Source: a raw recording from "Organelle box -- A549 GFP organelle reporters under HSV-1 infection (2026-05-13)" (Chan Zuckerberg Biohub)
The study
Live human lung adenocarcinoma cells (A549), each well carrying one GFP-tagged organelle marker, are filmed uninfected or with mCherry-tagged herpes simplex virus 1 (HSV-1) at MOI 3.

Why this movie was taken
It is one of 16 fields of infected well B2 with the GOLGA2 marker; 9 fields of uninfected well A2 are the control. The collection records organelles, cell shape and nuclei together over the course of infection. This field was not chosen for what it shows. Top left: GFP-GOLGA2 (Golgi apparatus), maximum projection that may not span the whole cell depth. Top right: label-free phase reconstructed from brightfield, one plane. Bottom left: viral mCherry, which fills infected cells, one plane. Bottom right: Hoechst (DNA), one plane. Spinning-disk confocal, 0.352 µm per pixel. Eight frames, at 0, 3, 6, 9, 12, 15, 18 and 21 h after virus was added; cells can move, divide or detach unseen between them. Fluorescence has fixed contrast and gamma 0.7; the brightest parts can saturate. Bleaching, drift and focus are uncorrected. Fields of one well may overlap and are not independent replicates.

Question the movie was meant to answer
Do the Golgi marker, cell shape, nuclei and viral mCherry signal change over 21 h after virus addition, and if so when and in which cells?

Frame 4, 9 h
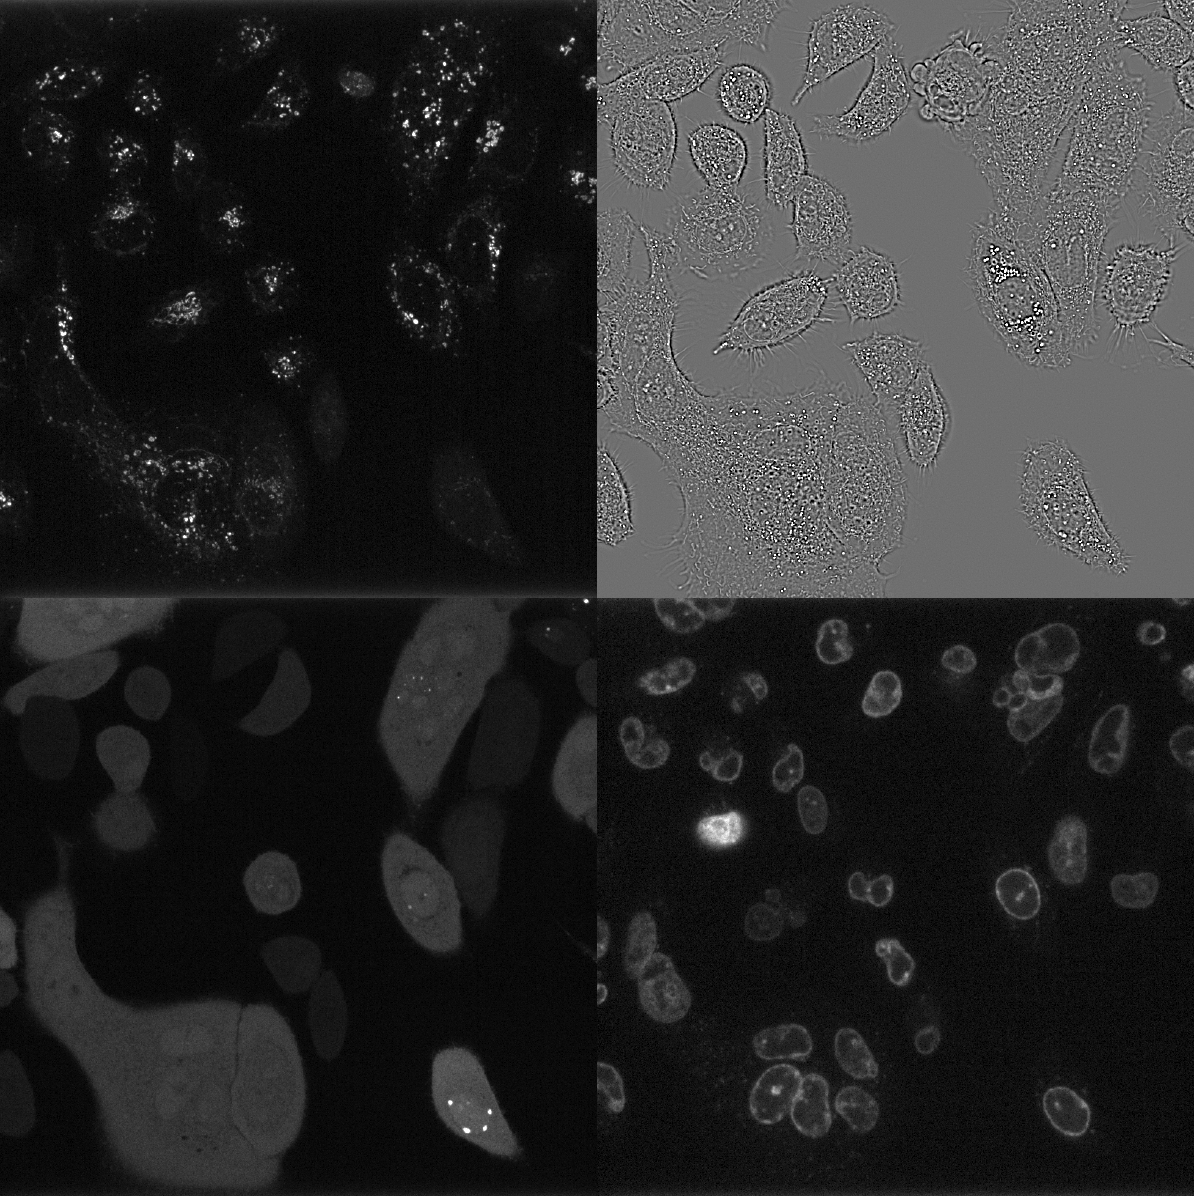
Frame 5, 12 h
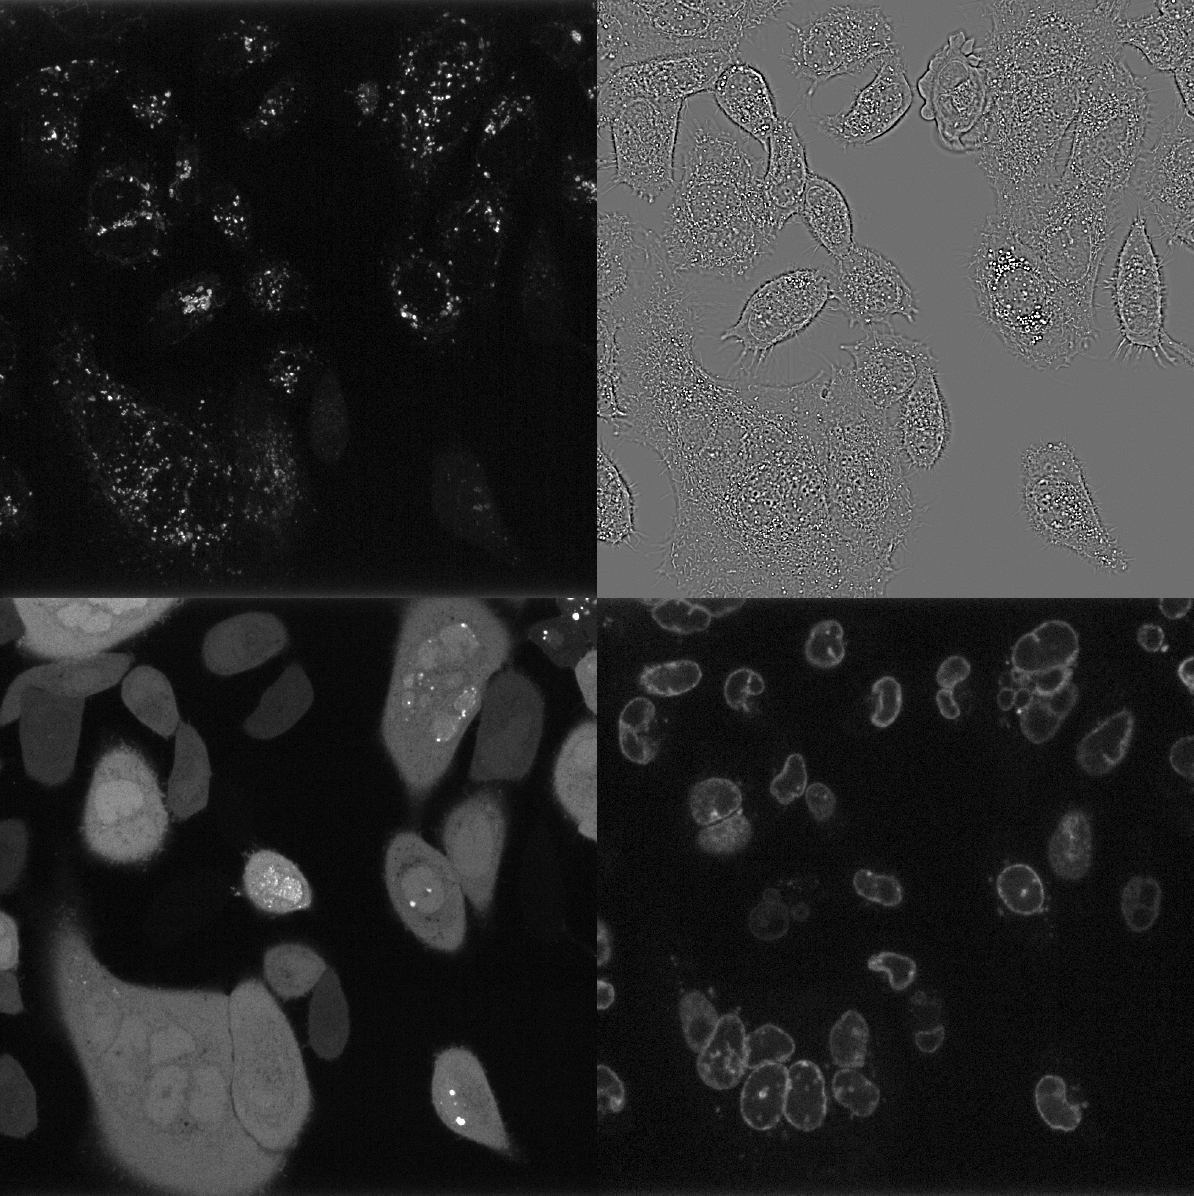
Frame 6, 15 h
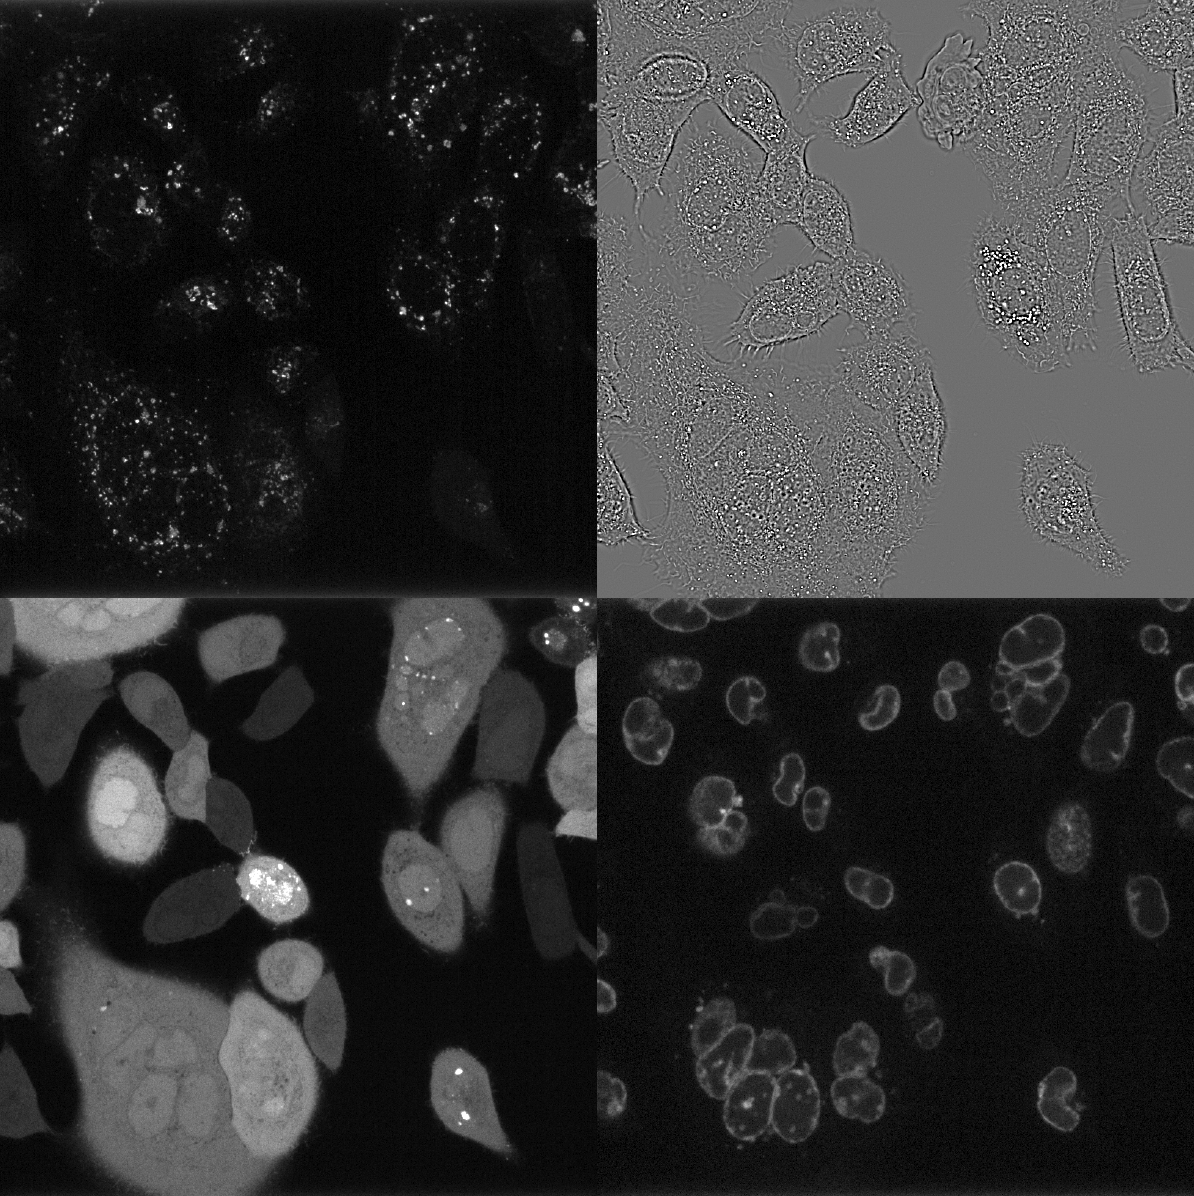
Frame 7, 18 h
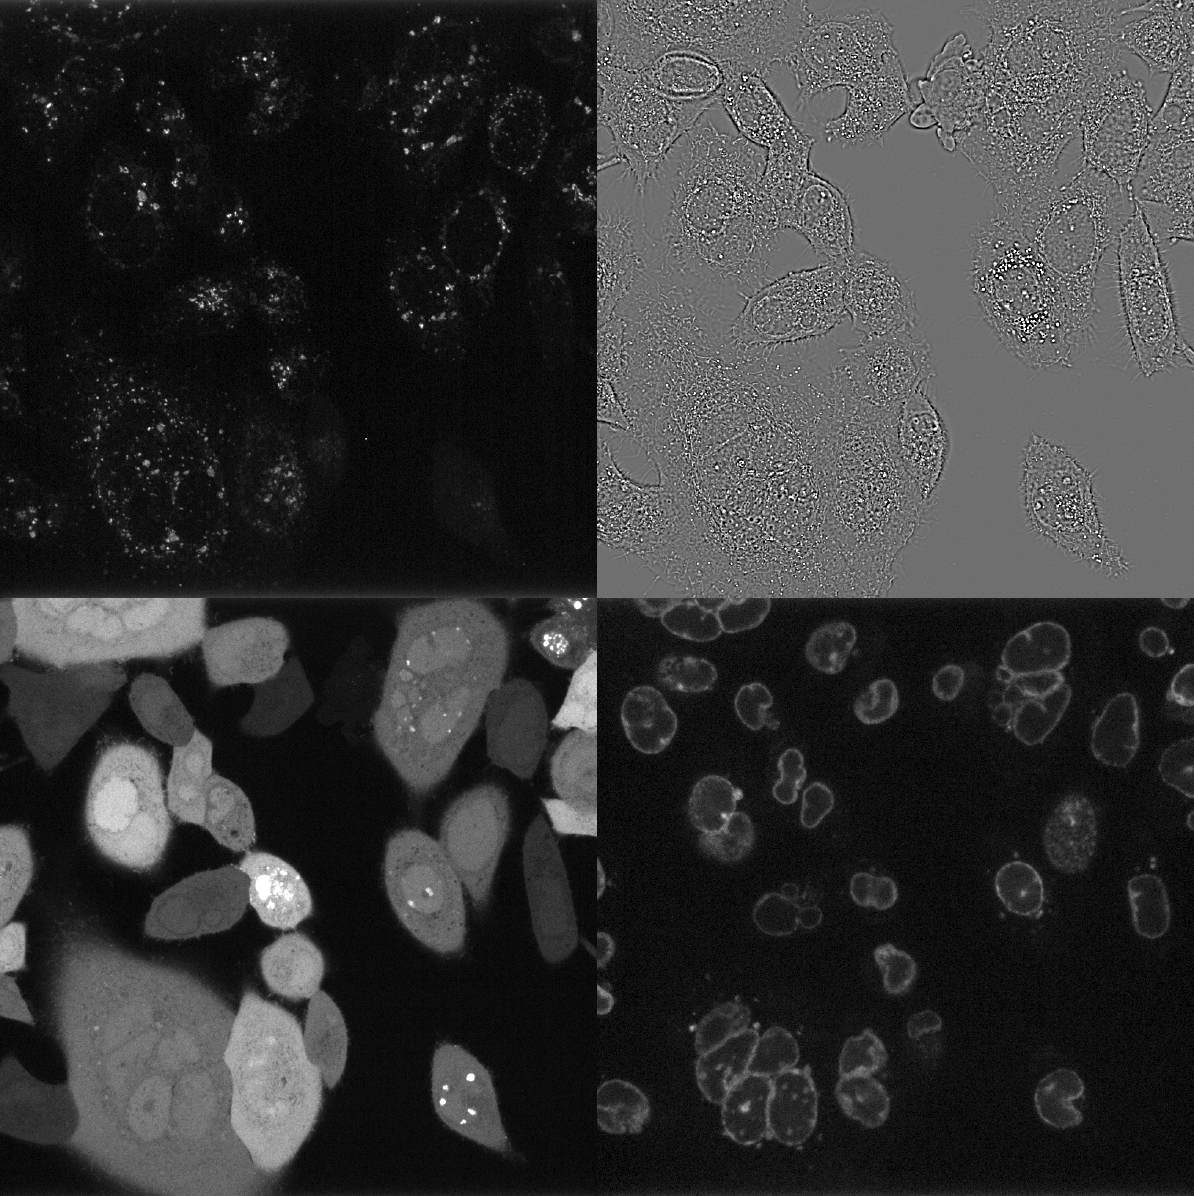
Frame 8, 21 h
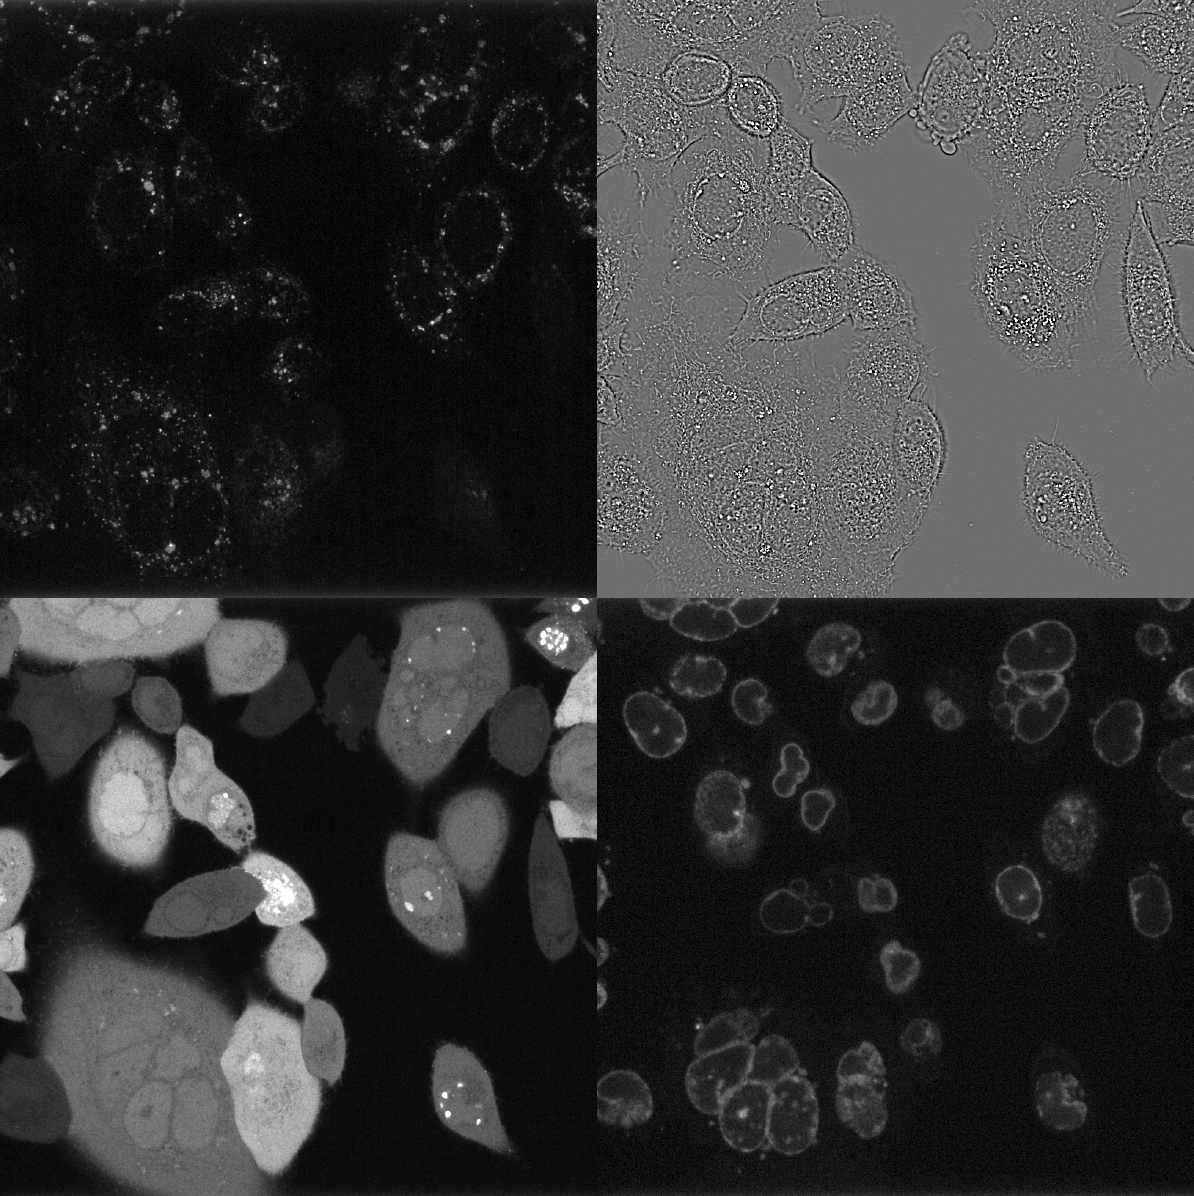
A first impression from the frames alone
Two fusion-prone infected bodies stay unfused for about 12 h while their mCherry levels diverge. Seen: a thin gap at 9-12 h becomes a sharp mCherry step at 15-21 h. The smaller body keeps brightening while the large syncytium levels off. Known: freely shared cytoplasm should equalise a soluble reporter. Inference: contact and infection are not enough for fusion here, although both bodies probably formed by fusion themselves. Possible causes are used-up or endocytosed surface glycoprotein, loss of receptor after infection, or an intact junction or gap. The single optical plane cannot exclude a narrow bridge elsewhere.

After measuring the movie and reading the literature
Two touching infected multinucleate cells stay separate
Two neighbouring herpes-infected cells with several nuclei stayed pressed together without visibly merging in all five snapshots from 9 to 21 hours, and 22 of 24 other-or-same hand-picked contacts between infected cells also kept a visible boundary from 15 to 21 hours.

What cannot be tested comes first. There is no membrane dye, mCherry z-stack, photobleaching or receptor stain, so true membrane contact, a very fine bridge and the cause of non-fusion are untested. The uninfected control has no mCherry.

What is seen is one pair of infected bodies, with five and two nuclei, that stay distinct in five of five snapshots from 9 to 21 h. At 9-12 h their mCherry is nearly equal (1.06, 1.10) and separation rests on a dark line, present in 27 of 29 contact segments; that dip also appears by chance in 16-23% of places inside the large body. From 15 h the evidence is firmer: 42 of 42 segments show a step above 1.25-fold, against 3-5% of interior places. The ratio reaches 2.04 as the large body stays at 68-69 units and the small one climbs from 61 at 12 h to 140 at 21 h.

The history corrects the first reader. At 6 h the presumed precursors differed about twofold, so the match at 9-12 h is transient. Merging of the brighter round cell with a thin, nearly negative cell would explain it by dilution, but this is inferred across 3 h, and failed division is possible.

Is it special? In four infected movies I hand-picked 31 contacts at 15 h and found 24 assessable. Seventeen kept a step at 21 h, five kept a dark line, one was unclear, and one in the main movie lost its line while the ratio fell from about 4 to 1.3-1.5, a possible late fusion. Because contacts were picked by a visible boundary, this shows that boundaries persist and says nothing of how often contacts fuse. Similar pairs of multinucleate-looking bodies occur in two of three other fields. Diverging levels are ordinary: other cells in the main field rose 1.04- to 5.4-fold from 12 to 21 h.

Could the data handling create it? Saturation is absent, gamma was undone, and mCherry is one unaveraged plane, so projection does not affect it. The single plane could hide overlap or a bridge; sampling every 3 h could hide brief events; reduced image size limits the gap's width. The mixing estimate uses assumed diffusion and geometry, and a 0.01 µm² bridge would escape it.

The reader's limited statement, that contact and infection did not suffice for fusion here, is supported. The proposed causes are not tested. The nearest opened paper, PMC5962101, reports that a gB syncytial mutant prefers uninfected neighbours. What remains new is a live example in A549, not a mechanism.

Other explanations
- Connected but poorly mixing, or a very narrow out-of-plane bridge. For: levels match at 9-12 h; single plane. Against: 42 of 42 step segments, interior uniform to 3-6%. With assumed values a 0.1 µm² bridge mixes in about 2 h, but 0.01 µm² in about 19 h, which would go unnoticed. About 5-10%.
- Overlap in depth without close membrane contact. For: overlap is seen in B_2_0; no z-stack. Against: moving, interlocking contour. GFP projection could not settle it. About 15%.
- Focus, thickness, bleaching or saturation as the source of divergence. Against: no saturation; both in the same plane; integrated signal also diverges. Thickness change not measured. About 5%.
- Small body is a failed division, not a fusion. For: its precursor is round at 6 h. Against: more diffuse GFP, and a thin cell disappears. About 25%.
- A specific refractory state (gD, nectin-1, gB removal). Not testable here. About 20%.

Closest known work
- PMC5962101 (opened, passages only), the nearest: HSV-1 fusion and PTP1B in Vero cells. It states that a gB syncytial mutant 'prefers to drive fusion with adjacent uninfected cells', so baseline fusion is higher at lower MOI. Same: limited fusion where neighbours are infected. Differs: fixed or flow endpoints, mutant or drug. Left as new: a live example of two multinucleate infected bodies staying apart, in A549, with independent reporter levels. Whether the same preference acts here is untested.
- PMC7948757 (opened, passages only): asynchronous, variable HSV-1 progression between cells; no fusion boundary.
- PMC8472851 (opened, passages only): review of HSV-1 glycoproteins and receptors in fusion; no passage on unfused infected contacts was found.
- PMC6570482, PMC5676043 (not opened; abstracts): single-cell variability.

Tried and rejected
- Automatic contact counting oversegmented nuclei; counts unused. Replaced by hand-picked contacts.
- Seven of 31 hand-picked contacts excluded: line crosses background, cells not touching in one frame, or ROI off the cell (numbers 8, 10, 15, 17, 27, 30, 31). Not blinded.
- First background fell on cells and gave false ratios 1.65 and 3.06; corrected in a check.
- GFP across the contact: noise-level.
- B_2_0 crescent ROI at 9 h fell on background; discarded.
- The 9-12 h dip test has 16-23% false positives inside the body.
- Fusion rate before and after 12 h, and infected-uninfected contacts: not measured.

